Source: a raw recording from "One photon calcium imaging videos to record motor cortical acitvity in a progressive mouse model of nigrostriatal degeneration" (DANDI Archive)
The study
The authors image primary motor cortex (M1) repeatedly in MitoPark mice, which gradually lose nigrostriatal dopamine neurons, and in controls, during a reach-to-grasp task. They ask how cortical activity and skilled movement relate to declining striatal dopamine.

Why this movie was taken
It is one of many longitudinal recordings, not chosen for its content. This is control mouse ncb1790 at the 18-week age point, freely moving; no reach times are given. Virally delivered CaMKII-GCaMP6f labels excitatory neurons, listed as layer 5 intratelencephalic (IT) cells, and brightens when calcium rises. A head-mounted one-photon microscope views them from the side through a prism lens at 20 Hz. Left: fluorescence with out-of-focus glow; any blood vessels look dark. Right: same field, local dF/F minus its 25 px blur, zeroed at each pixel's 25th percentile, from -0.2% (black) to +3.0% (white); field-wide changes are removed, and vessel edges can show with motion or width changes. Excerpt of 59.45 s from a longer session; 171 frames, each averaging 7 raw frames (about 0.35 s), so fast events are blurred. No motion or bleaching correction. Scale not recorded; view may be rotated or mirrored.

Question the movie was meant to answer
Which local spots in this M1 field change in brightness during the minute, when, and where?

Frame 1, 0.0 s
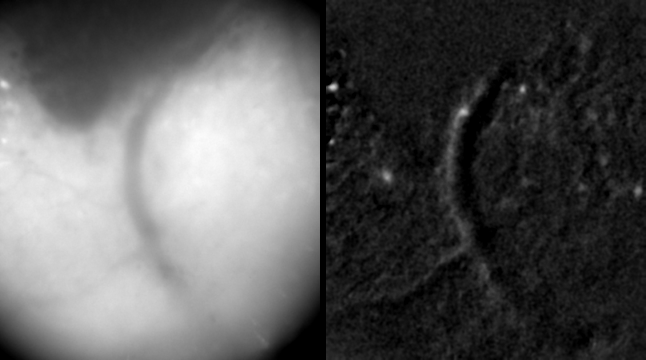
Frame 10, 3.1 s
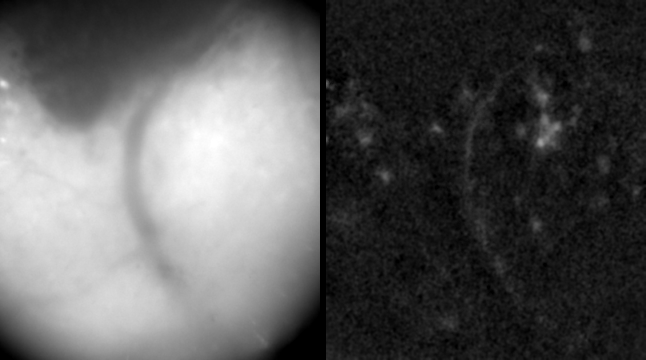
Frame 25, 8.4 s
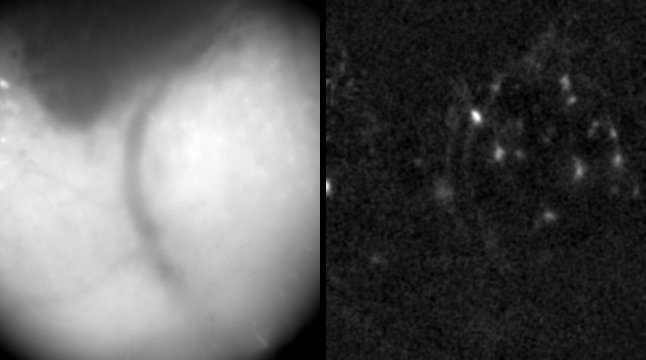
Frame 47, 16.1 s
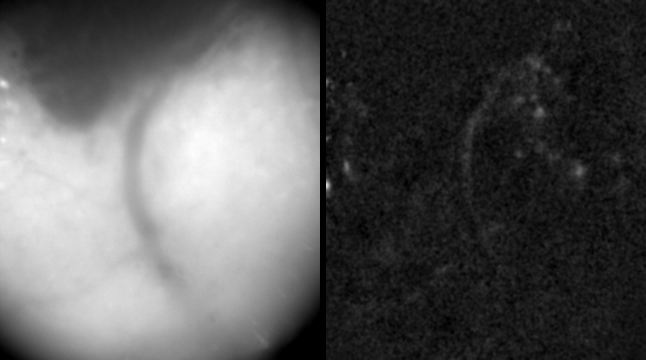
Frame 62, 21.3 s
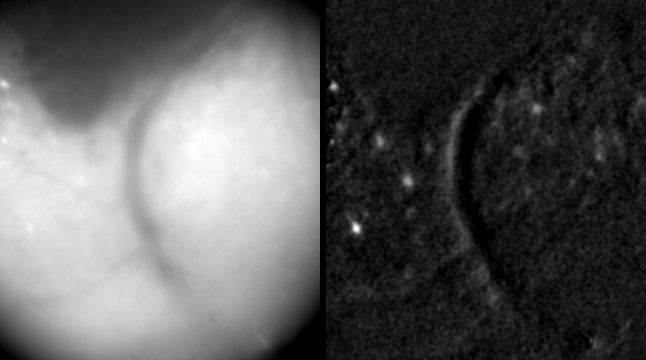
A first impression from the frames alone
The margin-cell group is silent through the stretch richest in tissue shifts. Seen: the margin group is active at about 7-20 s and 41.5-60 s and quiet at about 20-41 s. Many of the strongest paired vessel edges fall in the quiet stretch (21.3, 22.0, 29.0, 32.2, 34.6, 36.7, 39.9 s), when near-side cells, the inner chain and the lower cell take turns. At 0.0 and 56.0 s a strong shift also coincides with a quiet or decayed margin cell. The exception is 59.5 s, with a strong shift while the margin cell is bright. Inference: the population may switch between two regimes, with the margin group favouring stillness and the others movement. The notes treat displacement only as a nuisance, but in a freely moving mouse it may be a crude proxy for movement.

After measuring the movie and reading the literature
A motor-cortex cell group fires when tissue is steady
In one minute from a freely moving healthy mouse, a small set of motor-cortex neurons lit up together mainly when the brain image was steady (9 of 10 bouts), but the animal's behaviour is unknown and the pattern did not clearly repeat in the one earlier recording of the same mouse.

The claim lacks two tests: no behaviour video or reach times are supplied, and the rest of the session cannot be opened. The one same-mouse repeat, at 16 weeks, shows no relation to speed and a weak one to displacement.

What is seen is narrower than the first reader's title but firmer in its detail. A neuron cut by the left edge, with about ten cells elsewhere, forms a co-active group that fires at about 7-18 s and 42-60 s and is almost silent at 20-41 s, apart from a small event at 26.3 s. The picked frames are real shifts, all in the top 18 of 171, though of at most 1.4 px. That the quiet stretch is richest in shifts is not established: 8 of 16 peaks against 5.6 expected, P 0.16, and the first 7 s has the larger median displacement.

The finer relation is better. Nine of ten bouts begin in steadier-than-median frames; the opening one does not. Margin activity falls with shift speed (r -0.46, P 0.0008), and no 7 s block drives this. Partners chosen in one half and tested in the other are mostly negative with speed, 12 of 15 and 15 of 17, against 26 of 66 and 24 of 64 unselected cells. Some fixed partners show nothing, and displacement measured from the first frame shows no relation.

The processing could distort this but hardly create it. The right panel's blur subtraction and percentile zeroing are not the source, since traces were rebuilt from the left panel after registration. Edge slip gives a sixth of the observed variation. The relation survives removal of vessel sharpness, but background points also carry slight motion correlation, so weak single-cell tuning is not trustworthy. Seven-frame averaging blurs fast shaking, so true motion is underestimated. The greatest risk is the excerpt: about ten events in one minute of a 20-minute session could coincide.

The cause is inferred. Dependence on behavioural state is the best reading (about 60%), but stillness and posture or reaching at the food slit, which the source paper describes, cannot be separated. A discrete two-regime switch is not supported.

The nearest opened paper, PMC4451462, found 17 of 45 mouse M1 layer 5B cells suppressed and 24 of 45 enhanced by movement; the source paper reports down-modulated cells around grasps. What remains new is one group's link to image steadiness in one clip.

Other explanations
1. Margin cell slipping out of the field: <3%. A constant-brightness synthetic cell moved by the measured shifts varies sd 0.45 grey against 2.75 real, r -0.06 with displacement.
2. Focus change or residual registration error: about 10%. Against it, the relation survives removal of vessel sharpness (displacement -0.37, speed -0.42). For it, sharpness correlates -0.47 with the margin trace, and 80 background points show more motion correlation than shifted controls (displacement sd 0.142 against 0.114, P<0.02; speed 0.126 against 0.105, P 0.04; split-half 0.24 and 0.17), though only 1 of 80 falls below -0.3 against 15-16 of 82-86 cells for speed.
3. Coincidence of slow signals: about 27%. About 10 events, one minute, post hoc group, several motion measures without correction, no speed relation at 16 weeks; displacement measured from frame 1 gives r +0.13.
4. Reach or task-engagement cells rather than stillness cells: a version of the best explanation, roughly half of it; untested.
5. Discrete two-regime switch: not supported. First two components carry 13% and 12% of variance; bimodality coefficients 0.45 and 0.42 are below 0.555.

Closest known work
Nearest: PMC4451462 (opened, passages), Schiemann 2015: in mouse M1 L5B pyramidal cells, 17 of 45 suppressed and 24 of 45 enhanced from quiet wakefulness to movement. Same: opposite-signed cells with behavioural state. Differs: head-fixed patch clamp, movement measured, L5B rather than listed IT, no co-active group.
PMC13252005 (opened, passages): down-modulated M1 pyramidal cells and clusters around grasp in this dataset. Differs: aligned to reaches, not image motion.
PMC12095750 (opened, passages): M1 corticothalamic cells suppressed during movement; different cell class, movement measured.
PMC12192352 (opened, passages): macaque SMA/M1 one-photon imaging, cells increasing or decreasing with reach and co-active pairs.
PMC9265215 (not opened): miniscope shaking during free movement treated as a nuisance.
Left as new: only the link between one co-active group and image steadiness in one clip.

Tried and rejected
A check registration had a sign error, caught by its synthetic test and discarded. A check failed before finishing. Excess of shift peaks in the quiet window: P 0.16. Signed x displacement: r -0.02. Displacement from frame 1: r +0.13. Field-wide brightness against displacement: r -0.10. Edge slip: rejected. Two-state population: not supported. Field-wide spread test as replication: rejected because background points also exceed their null; ncb1796 and ncb1898 show no significant excess. Partner cells chosen on the whole clip were circular, so the cross-half test replaced them.

